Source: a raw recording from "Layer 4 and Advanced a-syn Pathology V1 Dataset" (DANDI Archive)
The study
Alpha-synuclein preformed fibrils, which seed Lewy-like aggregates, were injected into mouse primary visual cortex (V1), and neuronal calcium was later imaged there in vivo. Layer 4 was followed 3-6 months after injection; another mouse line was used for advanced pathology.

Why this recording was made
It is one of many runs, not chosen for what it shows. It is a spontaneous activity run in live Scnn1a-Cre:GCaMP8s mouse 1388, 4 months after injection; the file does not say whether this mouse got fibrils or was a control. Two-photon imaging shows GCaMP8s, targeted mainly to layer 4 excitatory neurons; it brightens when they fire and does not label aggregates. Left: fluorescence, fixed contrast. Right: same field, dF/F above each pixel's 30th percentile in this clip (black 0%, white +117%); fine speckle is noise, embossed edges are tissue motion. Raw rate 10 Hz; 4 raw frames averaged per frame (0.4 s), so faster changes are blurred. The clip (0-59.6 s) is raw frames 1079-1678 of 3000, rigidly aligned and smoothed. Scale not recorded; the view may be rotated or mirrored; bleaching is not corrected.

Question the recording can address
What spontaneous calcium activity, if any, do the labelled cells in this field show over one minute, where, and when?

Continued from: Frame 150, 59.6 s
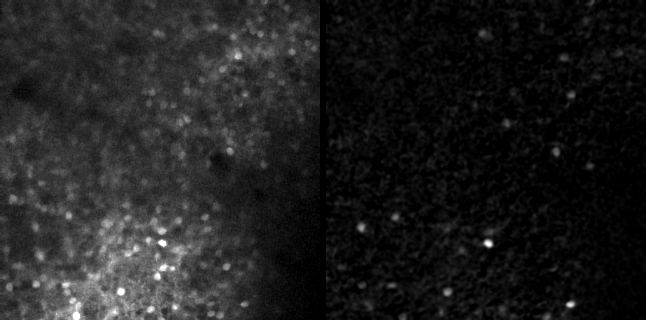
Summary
Layer 4 excitatory neurons combine thalamic and recurrent input with inhibition, and their spikes admit calcium that brightens GCaMP8s. Here they took turns being active. A mid-field neuron stayed at or near the display ceiling from 0 to 10.4 s, then declined, with a brief rebound at 15.2 s, while others rose and fell around it, including a dense-patch cell that burst at 9.6-10.0 s. At 14.4 s a row of four neurons along the patch's upper margin switched on within one frame, then wound down cell by cell to about 18 s. Two further groups followed at 21-26 s, one including the row's brightest cell. At 26.8 s diffuse signal fell field-wide by nearly a tenth in 0.4 s and activity thinned: of 165 cells that became active at some point, about 8 to 30 were raised at once before 26 s, but only about 2 to 5 from 28 to 54 s. A far-side neuron dominated this sparse period, strong from 33 to about 41 s, faint at 44 s and strong again from about 47 to 53 s. New cells had taken over by 59.2 s. Brief diffuse rises, as at 3.2, 6.0-6.4, 14.4-15.2 and 41.6 s, probably reflect shared drive to neuropil, with focus shift or motion contributing to some. Inhibition and thalamic input were not observed.

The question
The movie answers this partly. It clearly shows spontaneous calcium activity in scattered somata and small local groups, lasting from under a second to more than ten, with no field-wide somatic burst. The strongest evidence is the mid-field neuron (0.0 and 9.6 s), the dense-patch burst (9.6 s), the marginal row (14.4 s), the far-side neuron (37 s) and the upper-patch neuron (59.6 s). Timing is good to about 0.4 s, so firing order within groups is unresolved. Clipping hides peak size, and a cell active for most of the clip would raise its own baseline and look quiet. The dF/F baseline draws largely on the dim stretch after 26.8 s, which exaggerates diffuse signal before it; the thinning of somatic activity survives subtracting each cell's surroundings. Field-wide drops of similar size occur in other runs, so this one alone says little about the mouse. Regional brightening at 31.2 and 45.2 s carries motion edges. Diffuse rises, faint cells and the dim flank's silence are uncertain. Synuclein effects are not addressed.

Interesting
1. A few neurons held high calcium for 7 to 10 s or more, even with quiet neighbours. This could be repeated firing from persistent input or high excitability, or impaired calcium clearance. The duration is certain and the cause is not. Raised spontaneous activity has been reported in layer 2/3 of somatosensory cortex in another fibril model (PMC8643497), but this mouse's treatment is unknown. Unclipped, full-rate traces and cell-attached recording would separate the explanations.

2. Four neighbours in the marginal row switched on within the same 0.4 s at 14.4 s but faded separately. Shared input or mutual excitation could link them, as in the spontaneous ensembles described in layer 2/3 of mouse visual cortex (PMC8376248). The joint onset is clear, but the full row was recruited only once; its brightest member returned strongly at 22-26 s and the rest weakly. Pairwise correlations over all 3000 frames against time-shuffled data, then stimulating one member, would test this.

3. Several dense-patch somata stay bright in raw fluorescence but nearly flat in dF/F (0.0, 16.0 and 59.6 s), although others equally bright do burst. Overexpression, high resting calcium, poor cell health or steady activity could explain them. The pattern is fairly sure, its meaning unknown. Lifetime calcium imaging, checks for nuclear GCaMP and matched phospho-synuclein histology would help.

